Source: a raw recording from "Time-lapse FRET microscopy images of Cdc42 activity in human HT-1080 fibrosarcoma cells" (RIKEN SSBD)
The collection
HT-1080 cells carrying a FRET biosensor for Cdc42 (11 recordings) or Rac1 (8 recordings) were replated on collagen-coated glass for about 1 hour and filmed during spontaneous random migration, to relate local GTPase activity to edge protrusion and retraction.

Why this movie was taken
It is one of the Raichu-Cdc42 recordings, not chosen for any event. The cell is in 10% serum, with no stimulus or drug recorded. Widefield, 60x oil; two panels of the same field, each 111 µm wide (0.329 µm per pixel). Left, grey: CFP + FRET emission, the amount of membrane-targeted sensor, not activity. Right: FRET/CFP ratio, reporting Cdc42 activity, blue (1.52) to red (1.92); brightness follows sensor amount and very dim areas are black. There are 121 consecutive frames; the interval is uncertain (10 min listed, about 1 min thought likelier), so use frame numbers. Background was subtracted and channels smoothed; bleaching was not corrected, so slow whole-cell colour drift may be technical. Fine speckle is noise; ratios at dim edges or debris are unreliable. Bright debris passes around frames 113-115.

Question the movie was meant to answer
How does the cell edge move over time, and does local Cdc42 activity bear any relation to where it protrudes or retracts?

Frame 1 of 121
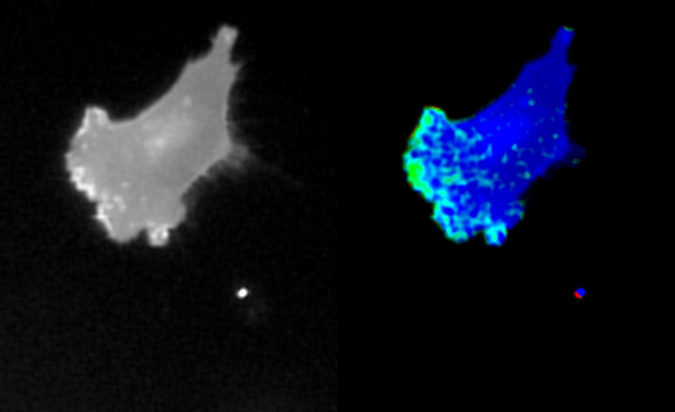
This HT-1080 fibrosarcoma cell, about an hour after plating on collagen, is already polarised, with its highest Cdc42 activity along one broad side and low activity through the body and the narrow tail. Cdc42 is a membrane-associated switch: GEFs load it with GTP and GAPs turn it off. In other migrating cells, active Cdc42 drives actin assembly through N-WASP and Arp2/3, and acts through PAK and polarity proteins, while myosin II contraction pulls in the rear. In the Raichu sensor, GTP-loaded Cdc42 binds a linked effector domain and raises FRET, so the ratio reports the local balance of GEFs and GAPs.

The broad side has a lobed margin where the sensor is bright, probably because ruffles stack extra membrane there. The ratio largely corrects for sensor amount, so its fall from about 1.65 at this margin to 1.57 some 6 µm inward suggests a real activity gradient. The margin is raised only relative to the rest of the cell: it is about a third of the way up the display range, while the rear half sits at the bottom of it, so differences within the body and tail cannot be read. The opposite side has smooth, concave edges, a thin tail and a corner trailing faint fibres, probably retraction fibres left as the edge withdrew.

This is the arrangement expected of a front and rear, but one frame cannot show movement. The movie will test whether the edge advances where Cdc42 is active, and which changes first.

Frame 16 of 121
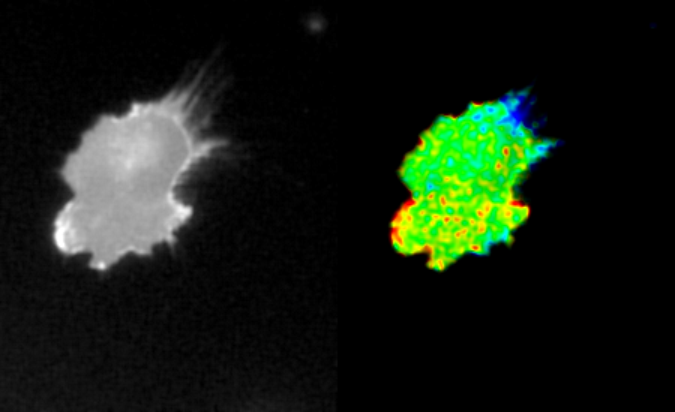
The cell has pulled in its tail and concentrated protrusion at its lower end, so the front-rear axis read from frame 1 now has support from movement. The tail withdrew roughly 30 µm, leaving a fan of retraction fibres, and the body behind became rounder; myosin II contraction and adhesion release probably drove this. Low ratios in the thin fibres are unreliable.

The front was selected in steps. Part of the originally active margin extended a point with a high ratio by frame 9, but by frame 13 its activity had fallen and it was withdrawing. Meanwhile high Cdc42 activity built up in the neighbouring lower lobe, already patchily raised by frame 6, which swelled outward by frame 16. This fits local Cdc42 activity supporting protrusion, perhaps with competing sites, but a causal order is not resolved.

The cell-wide ratio jump, largely complete by frame 6, coincides with no matching whole-cell protrusion and may be technical; the regional differences are safer evidence.

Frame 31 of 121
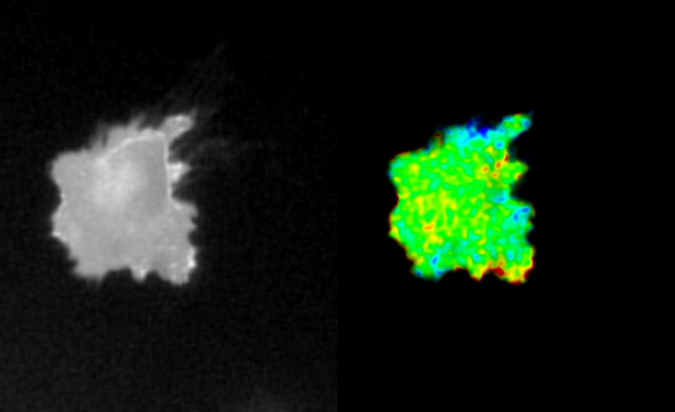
The cell has not kept the lower front I thought it had selected by frame 16: it now probes in several directions and has become a roughly square body with lobes at most corners, so polarity is weak. The lobes cycle through Cdc42 activity. The lower left one was highly active through frame 23, lost that activity by frame 26 while still extended, and had shortened by about 5 µm at frame 31. This suggests that activity fell before the edge withdrew. The opposite lower lobe was active through frame 24 as it extended, dimmed by 25-26, and drew in about 3 µm by 28; it then pushed out more than 4 µm as activity returned at 30-31. Here, too, a dip went with a partial withdrawal, and recovery with renewed protrusion. Such pulses probably reflect local GEF activation followed by GAP-mediated shut-off.

The old rear also reversed, sending a lobe of roughly 10 µm toward the retraction fibres from frame 26. As it grew, its ratio rose from far below the cell average to slightly above it at 28, with a brighter tip, then slipped below it again by 31 as growth stopped. Cdc42 may therefore take part in this reversal as well, although thin rear margins read low and part of the rise could come from the lobe being thicker than the fibres it replaced.

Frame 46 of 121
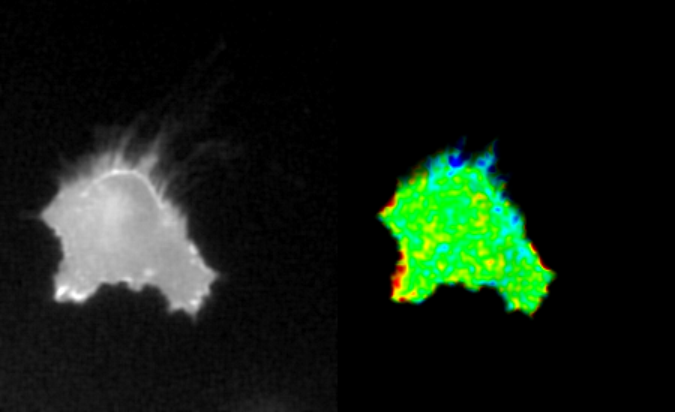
The cell has restored its original front-rear axis: the old rear withdrew again and the body moved roughly 10 µm away from it, so the lobe at the rear by frame 31 was only a transient reversal. That lobe collapsed by frame 36, leaving a smooth arched rear with a wider fan of retraction fibres. Cdc42 activity stays low along it, consistent with myosin-driven retraction, though ratios in the fibres are unreliable.

At the front, two lobes advance in turn. The lower right lobe extended with high activity through frame 36, then kept lengthening as its interior fell to low or intermediate activity by 41-43. Cdc42 activity may therefore help start protrusion without being needed at that level to maintain it. The lower left lobe, weakly active at frame 33, became strongly active by 43 as it ruffled and extended; which came first is unresolved, and moving ruffles can distort ratios. The edge between them became concave, probably under tension between two adhesive corners.

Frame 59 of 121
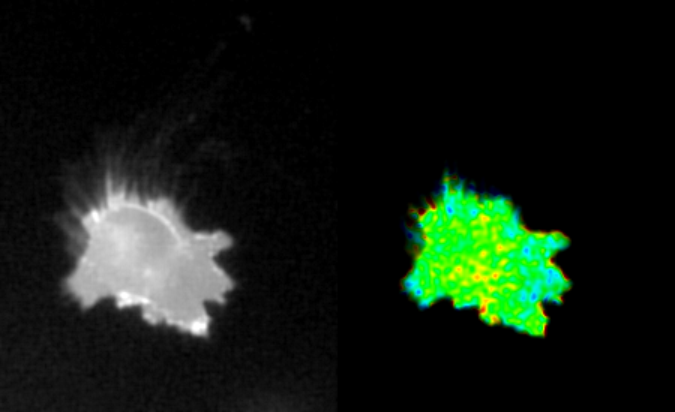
The cell is moving its front toward the lower right: it lets the lower left lobe withdraw while new protrusions fill the concave front and sprout from the right flank. The rear also advanced by roughly 10 µm, leaving more retraction fibres. Before that, a narrow point at the rear apex crept out about 2 µm by 50-51, its ratio rising toward the cell average by 52 and dropping again at 54 as it pulled back, though it is too thin for a confident ratio.

Cdc42 activity in the lower left lobe, strong at frame 46, fell progressively and was low at the tip by 55, before its clearest shortening by 59. This repeats the earlier order of falling activity and then withdrawal in the same region, probably GAP-mediated shut-off followed by contraction.

The concave edge began to ruffle by frames 54-55 beside modestly raised activity, then advanced by 59, so the tension I proposed did not prevent protrusion. On the right flank, a high-ratio rim at 46-49 preceded small lobes at 50-53, but the cell just behind that rim stayed near the cell average throughout, and right-facing rims read slightly high even where the edge is still. These lobes therefore give little evidence that a rise in Cdc42 activity started them.

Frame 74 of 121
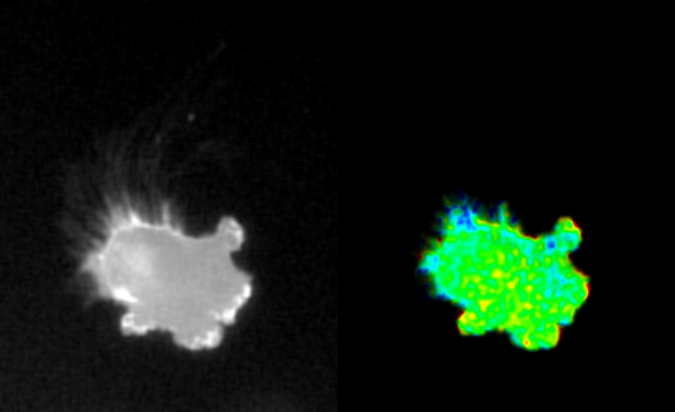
The cell is shifting its front farther toward the lower right, while its rear makes and then loses another transient protrusion. From frame 62 the upper left rear extended a short lobe along existing retraction fibres, reaching almost 5 µm at 66. Its Cdc42 activity rose from slightly below the cell average to somewhat above it at 65, then fell through 67-70 as the lobe narrowed to a taut point; it had collapsed by 74, probably through myosin contraction. The old lower left lobe also withdrew, with its activity already low.

At the front, the formerly concave edge now carries a distinct active lobe that was already raised by 67-69 and had grown by 74. The neighbouring lower lobe lost activity around 66-70 but regained it as it rounded and ruffled by 74, so a dip need not commit an edge to withdrawal. The right flank advanced about 4 µm between 70 and 74, and its low-activity interior climbed to near the cell average as it did so, without an earlier rise to announce it.

Thin high-ratio rims recur on right-facing edges, even between lobes, so a channel offset is possible and rims alone are weak evidence. Behind the cell, a small spot on the retraction fibres brightens roughly twofold without moving far, so it is gaining membrane or other sensor-bearing material there.

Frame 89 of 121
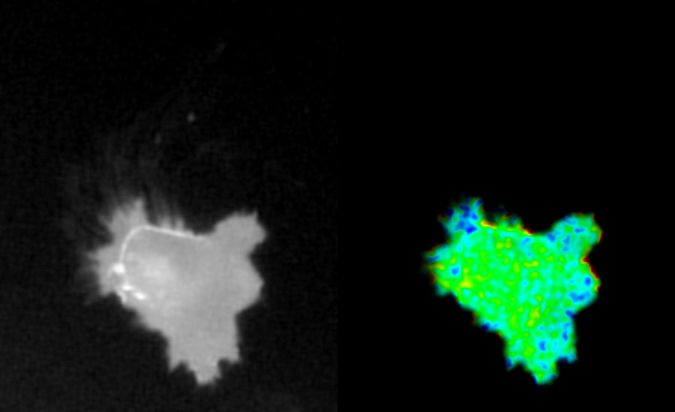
The cell is switching from ruffling to flat spreading and has protruded at both ends, so its polarity has weakened again. The bright folds along its margins at frame 74 largely disappear by 84-89, as the lobes become flat sheets with jagged corners and the spread area grows by about a tenth, probably because membrane stacked in ruffles is laid down on the collagen.

The lower lobe advances roughly 10 µm, almost all by 84, with modestly raised Cdc42 activity at its tip through 77-84. Activity then settles to about the cell average by 89 as extension stalls, without collapse. The upper right lobe also pushes out about 7 µm by 83 at average to slightly raised activity, then drops to low activity and loses about 3 µm by 86 before partly recovering. The active lower-left lobe of frame 74 instead merges into the flank by 77 and does not become the leader.

At the rear, a lobe appears between 81 and 84 and becomes part of a wider sheet. The bright arc at 89 probably marks the thicker body's edge behind it. At its upper tip, activity climbs from low to slightly raised by 85-86, then falls to low by 89, by which time the tip has already drawn back about 3 µm. The sheet's high-ratio rims face left and upward, so one fixed channel offset cannot explain every rim, though edge movement between exposures might.

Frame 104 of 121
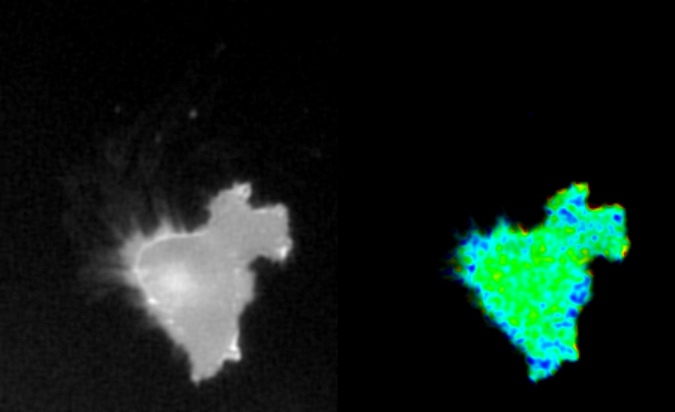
The cell is turning its front about a quarter turn, withdrawing the rear sheet and making the upper right lobe its main protrusion. This lobe ruffles by frame 91, grows roughly 10 µm mostly between 94 and 101, then splits into two prongs. Its interior is low to intermediate in Cdc42 activity at 89, but activity is raised several micrometres behind the rim at 95-98, while the lobe is growing, which is more convincing than rims alone. By 102-103 it has fallen back while both prongs stay extended, again suggesting a pulse linked to extension but not needed to hold the lobe out.

The rear sheet's upper tip, already low at 89, collapses by 94, probably through contraction. Its left part withdraws about 5 µm over the same frames with activity mostly near the cell average and no lasting fall, so a prior fall is not required. The lower lobe stalls and narrows with a low-activity tip.

High-ratio rims also line concave edges that are not advancing, further weakening rims as evidence. The slight whole-cell drop by 104 may be technical.

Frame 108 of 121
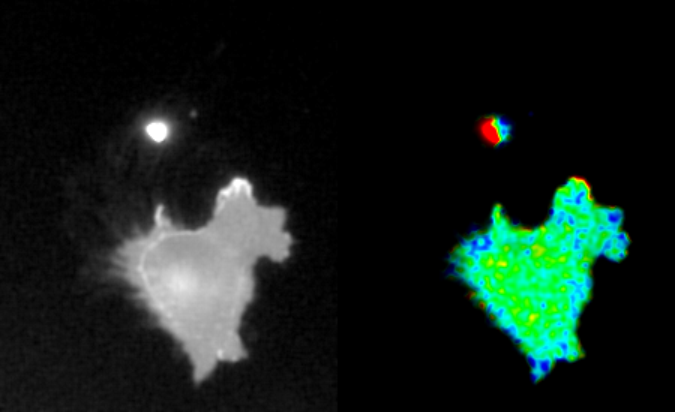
The cell is favouring the upper of its two prongs, which ruffles strongly from frame 105 and extends about 2 µm, while its neighbour loses its ruffles, flattens and keeps its length. Membrane probably folds back at the growing tip faster than it adheres. Both prongs remain mostly low to intermediate in Cdc42 activity. High ratios mark the growing tip, but ruffles make this weak evidence for local activation, and the edge between the prongs was similarly bright while barely advancing.

At the rear, a slender projection extends about 5 µm, already visible by frame 106. It contains intermediate activity by 108, though it is too thin for a confident ratio. It may be following old adhesions. The lower lobe becomes more sharply forked around a low-activity tip, consistent with contraction between adhesive points.

Drifting debris shows opposite ratio extremes on its two sides, supporting motion between exposures as an artefact; the much slower cell edges should be affected less.

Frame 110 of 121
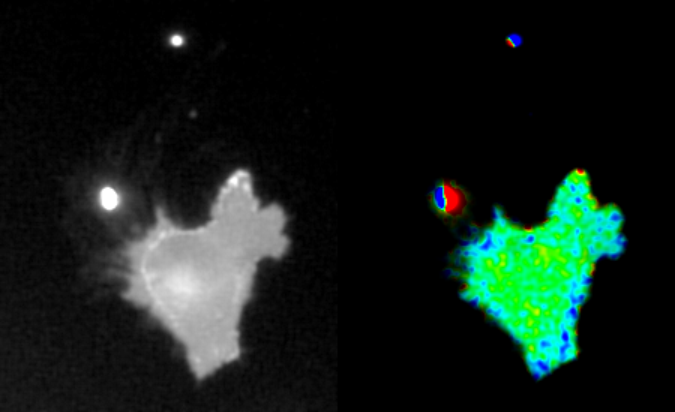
The cell is still favouring the upper prong, which advances another 2 µm or so and narrows toward a ruffled tip, while its neighbour rounds off without advancing. Cdc42 activity behind the tip of the growing prong stays close to the cell average, no higher than at frame 108, whereas in the neighbour it stays clearly below the average. The gap persists through all three frames and is larger than the frame-to-frame scatter, so it fits local Cdc42 activity favouring extension; the bright spot at the ruffled tip adds little.

The lower lobe loses its fork between 109 and 110. Its notch fills while both points hold or draw in slightly, leaving a blunt edge despite low activity. Contraction between adhesive points, which I proposed earlier, was therefore not holding that edge back for long; membrane probably spread into the gap.

At the rear, the slender projection stops growing and becomes a thin, tapered point, and its activity drops from around or above the cell average at 108-109 to below it at 110, although it is thin. Farther down the rear flank, the cell pushes out a small lobe, just starting at 109, with no clear rise in activity beforehand.

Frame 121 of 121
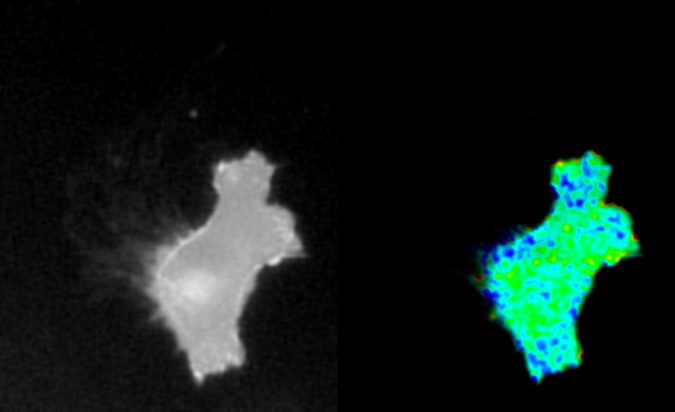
The cell ends with a clearer axis, drawing in its rear while both upper right prongs advance. The rear projection and the small flank lobe are gone by about 114, and the sheet shrinks toward the thicker body, leaving fibres. Contraction and adhesion release probably drive this; Cdc42 activity reads low along that margin, though it is thin.

The upper prong broadens into a blunt, ruffled head and advances about 6 µm, mostly from 112 to 118. Its activity stays slightly above the cell average through that advance, then drops at 119 as extension stalls without collapse. Its neighbour ruffles from 117-119 and gains about 4 µm by 121; its activity is still low at 116-118 and recovers only at 119-121, with or after the advance, so the upper prong was not a lasting winner. The lower lobe makes a brief pulse too: from low activity at 113 it becomes raised at 116-118 while it ruffles and advances about 3-4 µm, then falls and gives back roughly half by 121.

Overall, Cdc42 activity rises with protrusion in brief pulses, but it does not reliably announce an advance, nor is it needed at high levels to hold a lobe out.

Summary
This HT-1080 cell migrates by extending several lobes, keeping some and withdrawing others as its rear detaches. In other cells, Cdc42-GTP promotes actin assembly while myosin II contracts the rear; neither actin nor myosin is imaged here.

The cell starts polarised, with its highest Cdc42 activity along its lobed margin (frame 1), and retracts its tail by 16. Its front then proves unstable: it probes several ways by 31, restores its axis by 46, and shifts toward the lower right by 59-74. By 84-89 ruffles give way to flat sheets and both ends protrude, weakening polarity. The front then turns to the upper right, where a lobe grows mainly at 94-101 and splits into two prongs. These advance at different times, mostly 112-118 for the upper and 116-121 for its neighbour, while the rear sheet shrinks. Rear protrusions appear repeatedly but do not last. Local Cdc42 activity comes in pulses, probably reflecting shifting GEF and GAP balance. The whole-cell rise over the first frames is probably technical, since two of three other Cdc42 recordings examined begin the same way.

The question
The movie answers it in part: edge movement and local Cdc42 activity are clearly but loosely linked. From frame 20 on, activity 2-5 µm inside the edge, where rim artefacts matter least, is higher beside advancing edges and lower beside retracting ones in over nine frames in ten, yet edge speed explains only about an eighth of its variation. The match is best about one frame after the edge moves and weak before it, and three other Cdc42 cells show the same lag. So activity rises with protrusion or just behind it; it is a poor forecast. This resembles mouse fibroblasts, where coupling peaks 1-2 µm behind the edge and lags farther inward [PMC4010534].

Individual lobes agree: activity rose with extension (67-74, 95-98, 116-118), and a lobe that dimmed drew in and re-extended as activity returned (24-31). Activity fell before the lower left lobe withdrew twice (23-31, 46-59). There are exceptions: lobes stayed extended after activity fell (41-43, 89, 104, 119-121), and part of the rear sheet withdrew at average activity (89-94). High-ratio rims may be offset or motion artefacts, the frame interval is uncertain, and unperturbed cells cannot show causation.

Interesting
1. The rear sends transient protrusions toward its retraction fibres (26-36, 49-55, 62-74, 81-94, 105-114). In each, Cdc42 activity climbs to near or above the cell average as the lobe grows and drops as it stalls or withdraws. The recurrence is clear; the pulses are less so, because thin membrane reads low. Guidance by residual adhesions is a guess. Image paxillin or integrin with a volume marker, or sever fibres by laser, and compare where protrusions return.

2. The cell switches from ruffled lobes to flat sheets (74-89), gaining about a tenth in area, then ruffles again (91 onward). Stronger adhesion may lay stacked membrane onto the collagen. I am fairly sure of the shape change, not of its cause. Combine TIRF of adhesions with membrane-tension measurement, and vary collagen density.

3. A small spot appears on the fibre trail at about frame 57, well behind the cell, and brightens about fourfold by 101-106 while moving less than 3 µm; a fainter second one is distinct from about 71. Gradual growth in place fits a migrasome, which starts as a swelling on a retraction fibre and grows [PMC9950420], better than debris landing. Confidence is moderate at best, since a spot shows no structure. Test with tetraspanin-4 labelling and electron microscopy.

